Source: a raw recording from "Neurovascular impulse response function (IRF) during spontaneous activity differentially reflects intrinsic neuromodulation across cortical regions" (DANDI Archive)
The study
The authors use widefield imaging of dorsal cortex in awake, head-fixed mice to follow spontaneous neuronal calcium, neuromodulator release and haemoglobin together, with pupil, whisking and body movement as measures of arousal.

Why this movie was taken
It is one of many resting-state recordings, collected to relate neuronal activity to haemodynamics across brain states; this excerpt was not chosen for any event. Male Thy1-jRGECO1a mouse Thy1_307 with an implanted cannula; window over one hemisphere, anterior up (the picture may be rotated or mirrored). No stimulus. Left: population neuronal calcium (jRGECO1a). Middle: norepinephrine (GRAB-NE). Right: total haemoglobin (blood volume, from reflectance; dilating vessels brighten). All panels show the same field as change from each pixel's clip median, so static brightness is removed; brighter is more, darker is less. Black is outside the exposed cortex. Single cells are not resolved. 181 frames cover 54 s (0.3 s apart); in the middle and right panels every second frame is interpolated. Fluorescence was corrected for haemoglobin absorption, but vessel artefacts can remain; motion and bleaching were not corrected. Two-second mean pupil diameter was 46-56% of eye diameter (recording median 53). Spatial scale not recorded.

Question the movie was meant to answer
How do spontaneous calcium, norepinephrine and blood volume vary over time and across the cortex, and does their relationship depend on neuromodulation?

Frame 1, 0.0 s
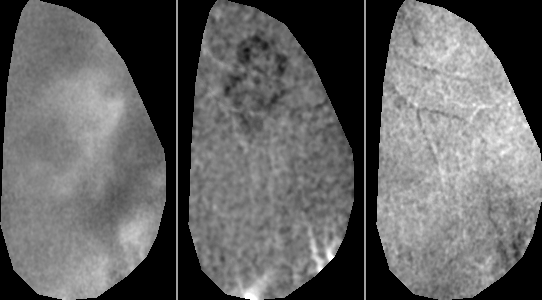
The dorsal cortex of this awake mouse is a sheet of interconnected areas whose pyramidal neurons fire together in shifting patterns even without a stimulus. Thy1-driven jRGECO1a reports their pooled calcium, including dendrites and axons near the surface. Locus coeruleus axons branch widely here and release norepinephrine, which GRAB-NE senses. In other work, local activity dilates arterioles and raises blood volume about a second or two later, while norepinephrine can constrict vessels, so the experiment asks how far each signal accounts for haemoglobin as arousal drifts.

At this moment neuronal activity is regional rather than global. Calcium is raised in a band through the mid-anterior cortex, probably sensorimotor, and in a separate patch near the posterior outer margin, with a quieter strip between them. Norepinephrine is near its median over most of the cortex, giving no sign of a widespread surge. The low double ring of spots over anterior cortex is probably a reflection of ring lighting, as used in a similar rig [PMC11177117], where haemoglobin correction would fail; the bright vessel-shaped streaks at the posterior margin may be vascular or motion artefacts. Blood volume is higher anteriorly than at the posterior outer margin, where calcium is high but haemoglobin low, so the two do not match everywhere. Some anterior surface vessels hold less blood than their median, possibly because they are narrower. One frame cannot reveal delays or causes.

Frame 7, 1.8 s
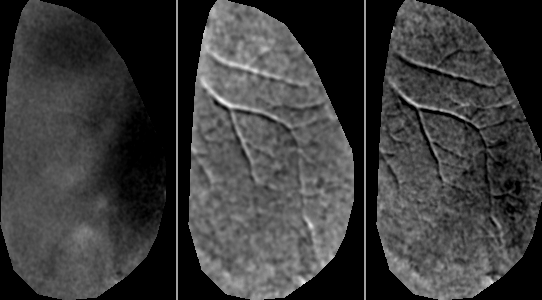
Cortical pyramidal neurons move from a brief regional burst into widespread quiet. Calcium intensifies in the outer mid-anterior and posterior patches over the first 0.6 s. The anterior activity then collapses by 1.2 s, while an outer posterior band outlasts it, and by 1.8 s most areas lie below their median, the outer cortex lowest. Only weak posterior activity remains. Such a quick drop probably reflects a synchronous lull in excitation, though motion could contribute.

Blood volume follows a different course: a fine branching network, probably arterioles, brightens across mid-cortex by 0.6-0.9 s, then tissue haemoglobin falls. That dilation may answer activity from before the clip, and the later fall is too close to the calcium drop to assign a cause. GRAB-NE does not rise with the blood loss: it is still slightly below its median at 1.8 s, and only the anterior ring fades. Norepinephrine-driven constriction therefore has no support here. The large vessels now show paired bright and dark edges in both channels, suggesting tissue shift; the earlier hint of narrowed anterior vessels may therefore be motion.

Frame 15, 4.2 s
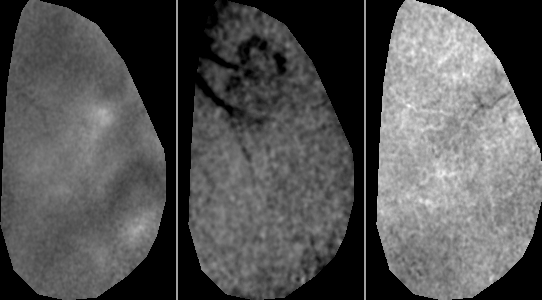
The quiet cortex restarts within 0.3 s: outer mid-cortical neurons fire together at 2.1 s, and raised calcium extends into anterior cortex by 3.0 s before collapsing across most areas at 3.3 s. Activity then returns more locally, in small mid-anterior and posterior outer patches at 4.2 s. This alternation suggests recurrent excitation passing between connected areas, followed by a shared lull.

Blood volume rises more slowly, first along the outer anterior cortex at about 2.7-3.0 s, then almost everywhere by 4.2 s, while a central patch lags and fine branches, probably arterioles, brighten. The early site fits dilation driven by the nearby burst, but activity before 1.8 s could also contribute.

GRAB-NE rises briefly across the cortex at 2.4 s, when blood volume is already recovering, and only then declines to 4.2 s. Easing noradrenergic constriction is therefore an unlikely trigger for the refilling, though it may help later. The darkest GRAB-NE areas are anterior vessels and the ring, so uncorrected absorption or movement could explain much of the decline. The large vessels' paired edges largely fade, supporting a transient tissue shift at 1.8 s.

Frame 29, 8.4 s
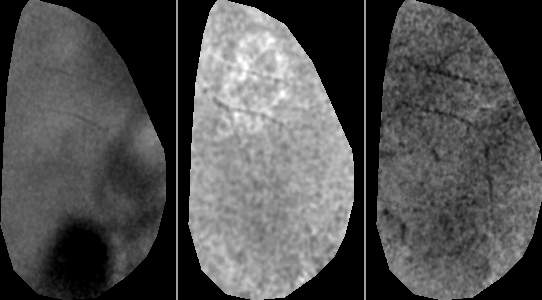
Cortical neurons pass from scattered local activity into a broad burst, then one posterior area falls nearly silent. Small outer patches flicker until 5.7 s. By 6.3 s calcium is high across most inner and posterior cortex, and by 6.9 s the burst is fading, though focal outer patches persist. A rounded posterior territory, probably visual cortex, then drops well below its median by 8.1-8.4 s. Neither of the other signals shows a comparably sharp patch, so synchronous loss of excitation within that area is likelier than a vascular artefact.

Blood volume peaks at 4.8 s, when branching vessels, probably arterioles, stand out, and then falls. Central and posterior inner arterioles refill by 7.2 s, about 0.9 s after the burst and where it was strong, which fits activity-driven dilation. The filling is brief: blood volume is low almost everywhere by 8.4 s.

GRAB-NE jumps across nearly the whole cortex at 6.6 s, during the burst, returns to median by 7.2 s, and climbs again by 8.4 s. The first rise has no vessel or ring pattern, so norepinephrine release is plausible. The second comes as haemoglobin falls, so norepinephrine could be overriding the dilation, but the anterior ring now turns bright, showing that absorption contaminates GRAB-NE at least there.

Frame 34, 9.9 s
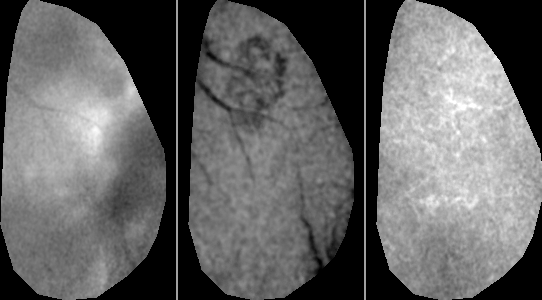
Cortical activity shifts from a few moving outer patches into a new central burst. A small active patch appears progressively farther anterior along the outer margin from 8.4 to 9.0 s, perhaps as excitation spreads between neighbouring areas, while the adjacent outer cortex deepens into quiet. The silent posterior territory recovers between 9.0 and 9.6 s, and mid-cortical neurons then fire strongly by 9.9 s.

Blood volume begins rising before that burst, so it must answer something earlier: probably the 6.3 s activity, the outer patches, or both. One outer branch, probably an arteriole, brightens first, followed by nearby anterior tissue and then most of the cortex. Posterior cortex instead becomes the least blood-filled region at 9.0 s, about a second after its neurons fell silent, and it lags in refilling. That delay and shared place fit dilation lost with local neuronal drive, and argue against a shared artefact.

GRAB-NE has dropped to about its median by 9.0 s but rises again at 9.6 s, when blood volume is already climbing. Easing noradrenergic constriction may therefore assist the start but does not track the filling. The large anterior vessels darken in GRAB-NE as haemoglobin rises, suggesting residual absorption or movement there.

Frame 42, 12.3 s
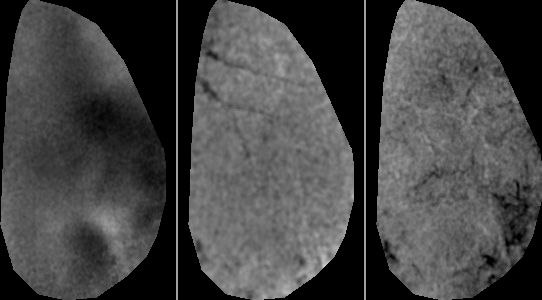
Excitation moves from central cortex into posterior cortex, while arterioles that had been filling reverse and lose blood. The central burst fades by 10.2-10.8 s. Neurons then activate along an arc and across the rounded posterior territory (11.1 s), followed by patches in neighbouring outer cortex. By 12.3 s that territory is silent again, with activity along its anterior-outer rim, while the central and outer areas are deeply quiet. This suggests burst and refractory quiet travelling between connected areas.

Blood volume peaks at 10.2 s, then falls from the outer side inward. The outer arteriole that filled early darkens first at its marginal end, as expected if constriction begins upstream, while long, smooth vessels, probably veins, stay full until 11.1 s. The outer loss may follow the earlier neuronal quiet there.

GRAB-NE rises as blood volume falls, consistent with noradrenergic constriction, but the two change nearly together and the vanishing ring again implicates absorption. Anterior vessels darken at 12.3 s without a general haemoglobin rise, so movement probably also contributes.

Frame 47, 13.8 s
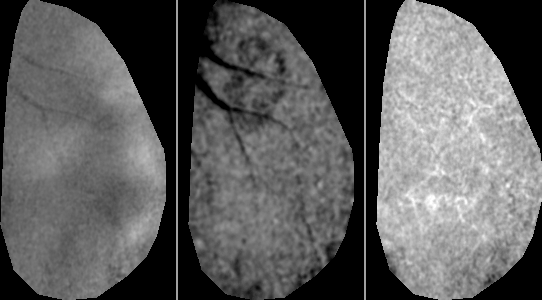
Cortical neurons rebound from deep quiet into a moving burst, and arterioles across most of the cortex then refill. The posterior territory and adjoining outer cortex are most silent at 12.6 s. By 12.9 s neurons fire together in the outer mid-posterior cortex and in a separate inner anterior patch. Activity then forms a weaker arc farther inward, followed by modest activity in posterior cortex and along the outer margin, as if excitation passes between connected areas.

Blood volume rises steeply only after 13.2 s. Branches that were dark at 12.6 s, probably arterioles, turn bright by 13.8 s. The timing fits dilation after the 12.9 s burst, but the rise is nearly cortex-wide and is not centred on it, so earlier activity or a shared arousal signal may contribute.

GRAB-NE falls alongside, consistent with constriction easing. However, its ring returns only as haemoglobin rises, again suggesting absorption. The anterior vessels darken earlier, in calcium too, pointing to an additional vascular or movement artefact.

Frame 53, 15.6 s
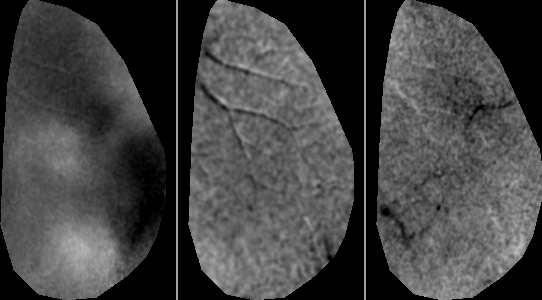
Blood passes from arterioles to veins, and constriction then begins in at least two arteriolar trees. The branching arterioles are full at 13.8-14.4 s. Long smooth vessels, probably veins, stand out most at 14.4-14.7 s and stay fuller as the surrounding tissue loses blood. An outer anterior arteriole darkens by 15.0 s, and a separate branch from the posterior inner margin follows by 15.6 s. Two marginal starts suggest that separate supply trees constrict upstream in sequence.

Neurons meanwhile fire in brief local patches: outer cortex at 14.1-14.7 s, posterior territory at 15.0 s and a focal outer anterior site at 15.3 s. By 15.6 s posterior and inner central areas are active while outer cortex is deeply quiet. Outer posterior cortex still holds blood, perhaps a delayed response to its earlier activity.

GRAB-NE rises from about 14.4 to 15.0 s, consistent with noradrenergic constriction, but falls again by 15.6 s while constriction deepens, most clearly in central cortex. Norepinephrine therefore does not track this blood loss closely. The fading of the ring as haemoglobin falls implicates absorption there, and the GRAB-NE vessels re-darken with bright edges, suggesting movement.

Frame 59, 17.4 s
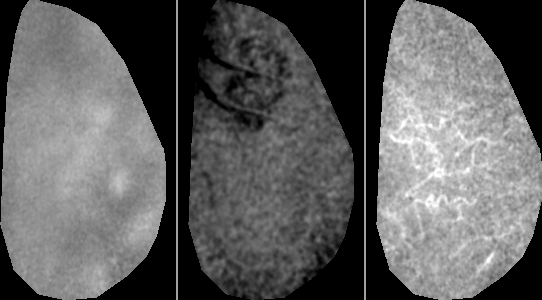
Constriction spreads inward through the arterioles, then reverses into strong dilation in about a second. By 16.2 s the blood loss that began in the two marginal trees has reached fine central branches. These refill slightly by 16.8 s and are strikingly full at 17.4 s, mainly in tortuous mid-cortical arterioles rather than the outer anterior trunk. Long smooth vessels empty later, the inner one by 16.2 s and an outer posterior one by 16.8 s, while nearby tissue is refilling. That lag supports their being veins draining the earlier constriction.

Neurons fire in outer cortex at 15.9 s and more broadly at 16.2 s, then in a stronger burst at 16.8 s. Refilling is under way by that burst, so earlier activity probably triggered it.

GRAB-NE falls most steeply after 16.8 s, once refilling has begun, so easing noradrenergic constriction is unlikely to be the sole trigger. Its returning dark ring, and bright streaks near the emptied posterior vein, suggest absorption contributes, perhaps with movement.

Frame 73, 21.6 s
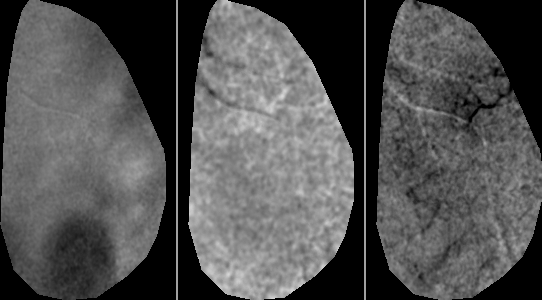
Arterioles run through two cycles of constriction, each starting in the outer anterior tree. Its marginal trunk darkens by 18.0 s while central arterioles are still full, and by 19.2 s blood volume is low across the cortex. At 18.9 s neurons are active along the outer margin and in posterior territory while central cortex is quiet; by 19.2 s outer mid-cortical neurons fire in a strong burst, the largest local event of this period. By 19.8-20.1 s blood volume is highest in anterior and outer cortex and lags centrally, fitting dilation about 0.6-0.9 s after that burst. Long smooth vessels, probably veins, stand out at 20.1-21.0 s and stay fuller as the same trunk darkens again and its branches follow by 21.6 s.

Posterior neurons fall quiet by 19.2-19.5 s, sparing a weak core, while a more central arc fires. They partly recover, then fall deeply silent at 21.6 s, with no matching patch in the other signals.

GRAB-NE is still low when the trunk darkens at 21.0 s and high only at 21.6 s, so this constriction probably did not begin with a detectable norepinephrine rise. The bright GRAB-NE branch over the darkened arteriole suggests residual absorption.

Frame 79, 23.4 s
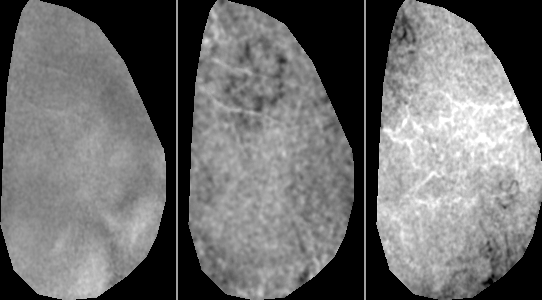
A strong local burst is followed by local filling of blood vessels, the clearest such pairing so far. Neurons along the outer mid-cortical margin fire together at 21.9-22.2 s, while constriction is still spreading into central arterioles. By 22.8 s blood volume has risen beside that margin, although central arterioles remain dark. Filling then becomes nearly cortex-wide, with tortuous arterioles strikingly full by 23.4 s. The shared location and roughly 0.6 s lag fit activity-driven dilation, probably carried onward by signals along vessel walls or by a shared arousal input.

The posterior territory rebounds from silence into a burst at 22.8 s. The neighbouring outer posterior cortex, quiet earlier, still lacks blood at 23.4 s. Long smooth vessels, full at 21.6 s, are dark by 22.8 s, supporting delayed venous emptying.

GRAB-NE climbs across the cortex to its highest level so far at 22.8 s, while blood volume is very low except at the outer margin, then falls by 23.4 s to a level still above median. Norepinephrine may hold central vessels constricted while local activity dilates the margin; its easing may help the wider dilation but did not start it. The ring inverts with haemoglobin, so absorption exaggerates the fall there.

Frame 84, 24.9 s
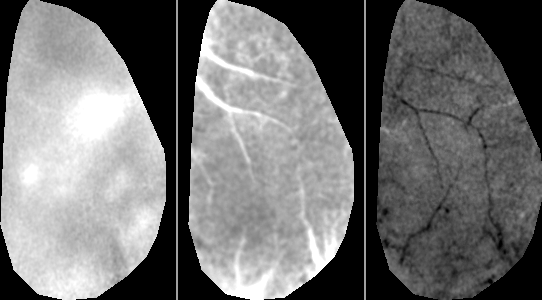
The cortex enters an arousal-like state: neurons fire broadly while blood volume falls almost everywhere. Activity is modest until 24.0 s, apart from a small outer anterior patch. At 24.3 s neurons fire along a band from outer anterior to central cortex and in posterior patches. By 24.9 s the outer anterior focus dominates, with a small separate inner patch, and calcium stays raised across much of the cortex. The pupil has widened from about 47% of eye diameter at 12-16 s to 56%, and body movement is the strongest so far, which supports arousal.

Central arterioles are still full at 24.0 s and empty by 24.6 s, so at this sampling the loss and the burst cannot be ordered. Unlike earlier cycles, the outer anterior arteriole darkens along its inner limb while its marginal end stays bright, arguing against a marginal start. The long smooth vessels, probably veins, turn sharply dark by 24.9 s instead of filling late, so altered venous pressure or movement may contribute.

GRAB-NE is raised across tissue by 24.6 s, alongside the burst and the blood loss, so norepinephrine may drive or deepen constriction. Its brightest signal lies along vessels, including some that lose blood, so absorption or movement exaggerates the surge there.

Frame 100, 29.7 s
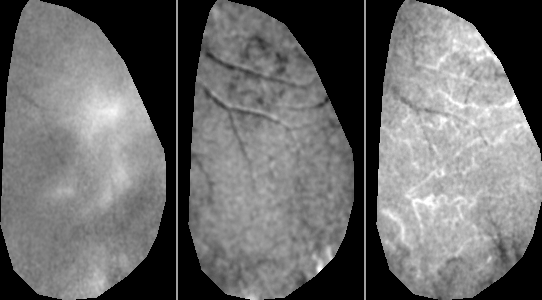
The broad burst is brief, but the aroused state outlasts it. Calcium falls steeply by 25.8 s and reaches its median by 27 s, whereas GRAB-NE stays clearly raised through 29.4 s and the pupil remains at 54-56% of eye diameter. Blood volume meanwhile stays at or below its median from 24.6 to 28.8 s, an unusually long low phase that fits noradrenergic constriction, although this is only an association. Within it, the outer anterior arteriole and nearby central branches refill at 25.8 s, about 1 s after the outer anterior burst, fitting local dilation. The GRAB-NE vessel streaks and sharp dark veins largely vanish together, so movement probably contributed at 24.9 s.

Central arterioles fade by 26.4 s, but the outer trunk stays fuller until 27.6 s, again without an upstream start. Blood loss is deepest at 28.8 s around the inner anterior vein, which had been darkening since 26.4 s.

Neurons along the outer anterior margin fire strongly at 28.2 s, and arterioles refill almost cortex-wide by 29.7 s. The filling extends far beyond the burst, suggesting conducted dilation or a shared input, and outer posterior cortex still lacks blood. Refilling is under way at 29.4 s while GRAB-NE is still high, so its later fall did not start it.

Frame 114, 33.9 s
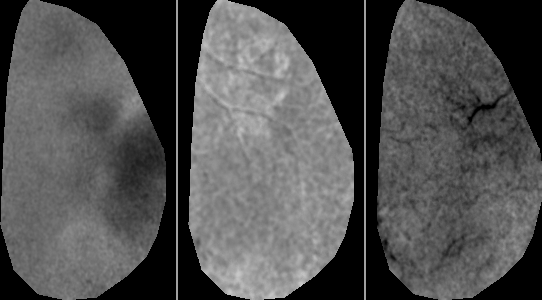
The vessels complete one constriction, recover unevenly, and begin another from a single upstream arteriole, while neurons fire one of the strongest bursts so far. Activity spreads from outer anterior cortex at 29.7-30.0 s to most central and anterior areas, peaking at 30.6 s. Blood volume is already at its peak by 30.0-30.3 s and then falls for more than a second, while GRAB-NE climbs from well below median to high by 31.8 s. The broad burst is thus followed by more norepinephrine and less blood, consistent with noradrenergic constriction opposing dilation. Central arterioles fade while the outer anterior trunk stays full until 31.2 s. The long smooth vessels darken at 31.8 s rather than filling late, while GRAB-NE brightens along them, implicating absorption or movement.

The posterior territory falls silent briefly at 31.8 s, and posterior cortex is the least blood-filled at 32.4-33.0 s, fitting lost local drive. Blood held along the outer mid-cortical margin at 32.4 s fits dilation after its focal activity at 31.8 s.

By 33.9 s the outer anterior trunk and its branches are sharply dark, ahead of most arterioles, so where constriction starts varies. Outer cortex quiets from 33.3 s, so lost drive may favour this, although a small patch near the trunk is still active. GRAB-NE is near median at 33.0-33.6 s and gives little warning.

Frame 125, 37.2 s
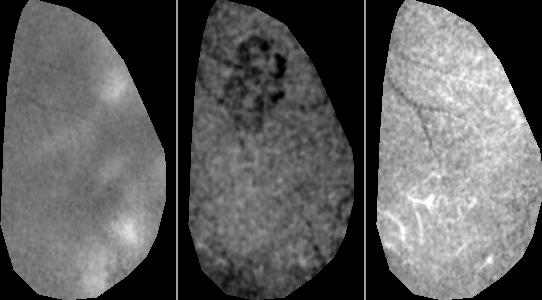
Constriction spreads from the outer anterior trunk through its branches by 34.5 s, then appears in a second marginal arteriole by 35.1 s, before reversing into broad dilation. Long smooth vessels darken by 35.4 s and stay dark at 37.2 s while the tissue refills, as expected of veins draining the preceding low-volume phase. Faint matching lines in calcium suggest movement or absorption adds to this.

Silent outer mid-cortical neurons rebound into a burst at 34.5 s, and activity then appears farther anterior along the margin by 35.4 s. Tissue beside that margin has refilled by 36.0 s while central cortex lags, fitting activity-driven dilation. Yet the fullest arterioles at 37.2 s are posterior and inner. They begin filling by 36.0 s, before posterior neurons burst at 36.9 s, so conducted dilation or a shared input probably started this and the burst may have added to it. Outer posterior cortex refills last.

GRAB-NE stays fairly steady outside its ring while constriction deepens, then falls as refilling begins. Easing noradrenergic constriction may help, but the ring again inverts with haemoglobin, implicating absorption there.

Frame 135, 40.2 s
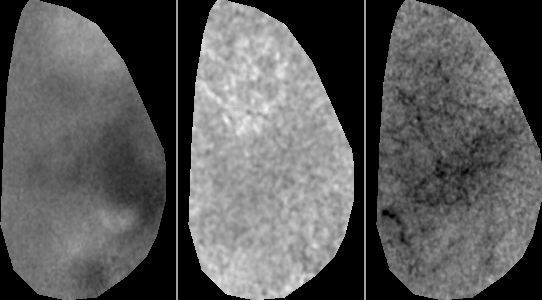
Constriction again starts upstream, this time against a broad burst of neuronal activity. The outer anterior arteriole is still filled at 37.8 s and dark by 38.4 s; neurons burst broadly between these samples, at 38.1 s, with the posterior territory firing hardest, so which came first is unresolved. Posterior inner arterioles are still full at 39.0 s and fade next. One has lost blood at its marginal end by 39.6 s and along its length by 40.2 s, consistent with constriction spreading downstream. Long smooth vessels, dark at 37.2 s, stand out by 38.7 s, fitting delayed venous filling.

The burst therefore brings no general filling. However, posterior cortex and the outer anterior margin, where neurons fire at 38.7 and 39.6-39.9 s, keep more blood than mid-cortex at 40.2 s, so local dilation may partly offset the constriction. Outer mid-cortical neurons fall silent from 39.3 s, too late to start it.

GRAB-NE climbs across tissue to 40.2 s, about 2 s after the burst, but is still low when the trunk is dark at 38.4 s, so norepinephrine may deepen the constriction without initiating it. The ring's inversion suggests absorption exaggerates the rise there.

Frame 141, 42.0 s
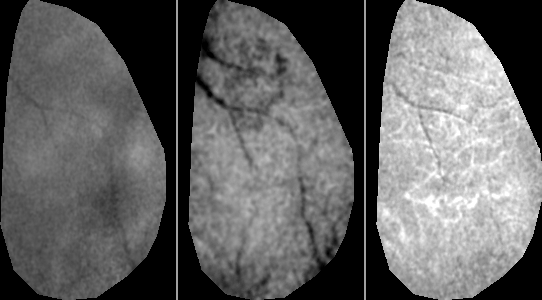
Constriction releases from the edges inward, and central arterioles then refill steeply. The outer anterior cortex regains blood by 40.8 s, beside neurons that fired at 39.6 and 40.5 s, and the posterior inner arteriole recovers at about the same time. Central and outer mid-cortical arterioles stay dark until 41.4 s; outer mid-cortical neurons were deeply silent at 40.5 s, so lost drive may have prolonged the constriction there.

Excitation then moves between areas: outer posterior neurons burst at 40.8 s while the posterior territory beside them falls silent, and a more anterior, inward focus fires at 41.4-41.7 s. By 42.0 s tortuous arterioles are full almost cortex-wide. The timing fits dilation after the 40.8 s burst, but its reach again suggests conduction or a shared input.

Long smooth vessels darken as tissue refills, fitting delayed venous emptying, though matching lines in calcium and GRAB-NE suggest added movement or absorption. Norepinephrine changes little outside its inverting ring before refilling, so its withdrawal is an unlikely trigger.

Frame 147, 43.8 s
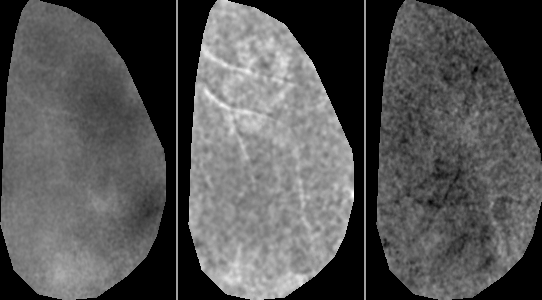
Constriction again starts in the outer anterior arteriole, this time at about the onset of a modest neuronal burst; sampling cannot show which came first. That trunk is still filled at 42.0 s and sharply dark by 42.6 s, while tortuous central arterioles are still full. Those fade from 42.9 s; a straight posterior arteriole darkens first toward its posterior end (43.2 s), then farther forward, and central blood volume is lowest by 43.8 s.

Neurons meanwhile fire at a central-outer focus and an outer posterior patch at 42.6 s, then in three outer patches at 42.9 s. Posterior territory follows by 43.5 s as outer anterior cortex quiets. Outer mid-cortex and nearby posterior branches keep more blood, suggesting local dilation partly offsets the constriction.

GRAB-NE reaches its low at 42.6 s, then climbs strongly to 43.8 s, so norepinephrine may deepen and spread the constriction but did not visibly start it. The ring inverts again, but at 43.2 s the long smooth vessels, probably veins, brighten in both channels, which simple residual absorption cannot explain; overcorrection or movement is likelier there.

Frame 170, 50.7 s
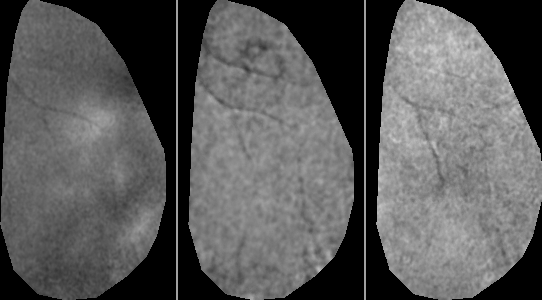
Arterioles refill, then constrict again in a staggered wave. Central arterioles are darkest at 44.4 s, when a strip of outer-margin neurons is still active; outer cortical neurons reach their deepest silence only at 44.7-45.0 s, so that silence did not cause the loss, though it may prolong it. By 46.2 s those neurons rebound beside the mid-posterior margin and blood volume is high, but the outer anterior trunk is already dark. At 47.4 s its branches and nearby tissue have lost blood while posterior cortex is strikingly full. By 48.3 s this tree has largely recovered and an outer posterior tree has darkened; loss is nearly cortex-wide at 49.5 s. Separate supply trees thus probably constrict in sequence. The posterior tree darkens where neurons are active and before they fall silent, so lost drive is an unlikely trigger.

GRAB-NE is low when the anterior trunk darkens, again not announcing constriction. At 47.4 s it is high anteriorly and low posteriorly, mirroring haemoglobin: regional norepinephrine could explain this, but absorption is likelier.

By 50.7 s tissue refills, centre last, while long smooth vessels, probably veins, remain dark. Matching lines in all signals suggest movement contributes.

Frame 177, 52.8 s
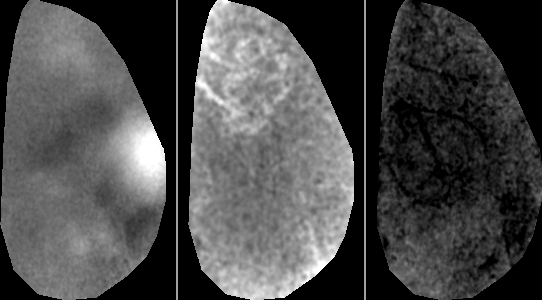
Arterioles finish a broad dilation, then constrict so strongly that almost the whole cortex loses blood. Tortuous inner and central arterioles fill by 51.0 s, as a central neuronal burst peaks, and remain full to 51.6 s. Refilling was under way before that peak, so earlier activity probably began it and the burst may have prolonged it.

By 52.2 s the outer anterior trunk is sharply dark, as is a posterior inner arteriole, mainly near its marginal end: again upstream starts in separate trees. An outer posterior vein still holds blood. Neurons fire strongly along the outer margin only from 52.5 s, so this burst did not start the loss, and any dilation it evokes is not yet visible at 52.8 s.

GRAB-NE is at a low at 51.6 s and has risen by 52.2 s, but is still below median over most cortex although blood volume has already collapsed; it passes its median only at 52.8 s. Norepinephrine may therefore deepen this constriction, but is unlikely to have started it alone. Its inverted ring implicates absorption there. The inner anterior veins darken with the tissue rather than draining late, so movement or altered venous pressure may contribute.

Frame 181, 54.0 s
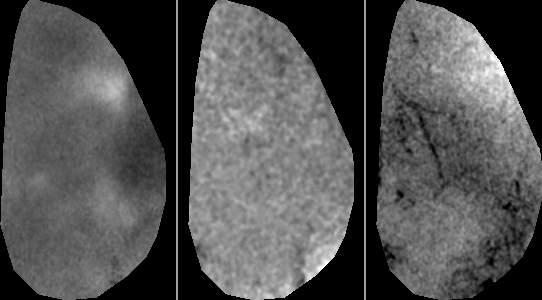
The constriction releases from the outer anterior margin inward, soon after neurons along the outer mid-cortical and outer anterior margin burst. The main burst collapses into deep quiet by 53.1 s, as blood volume begins to recover. The lag of about 0.6-0.9 s from its start fits activity-driven dilation. Filling is strongest anteriorly, where neurons had also fired at 52.5 s and fire again from 53.4 s, rather than farther back where the burst was stronger; regional differences in supply, conducted dilation or a shared input may explain that.

Central and outer posterior cortex still lack blood at 54.0 s. The long inner anterior veins stay dark while nearby tissue refills, fitting delayed venous refilling, though fine matching lines in GRAB-NE at 53.4 s suggest movement.

GRAB-NE is still raised at 53.4 s as blood returns and falls only by 54.0 s, so easing noradrenergic constriction did not start the refilling. It stays high in outer posterior cortex, where blood remains low: regional norepinephrine or residual absorption could explain that. Across the clip, local activity often matches where filling begins, whereas calcium rises shared by the whole cortex tend to be followed about 1.8 s later by higher GRAB-NE and less blood.

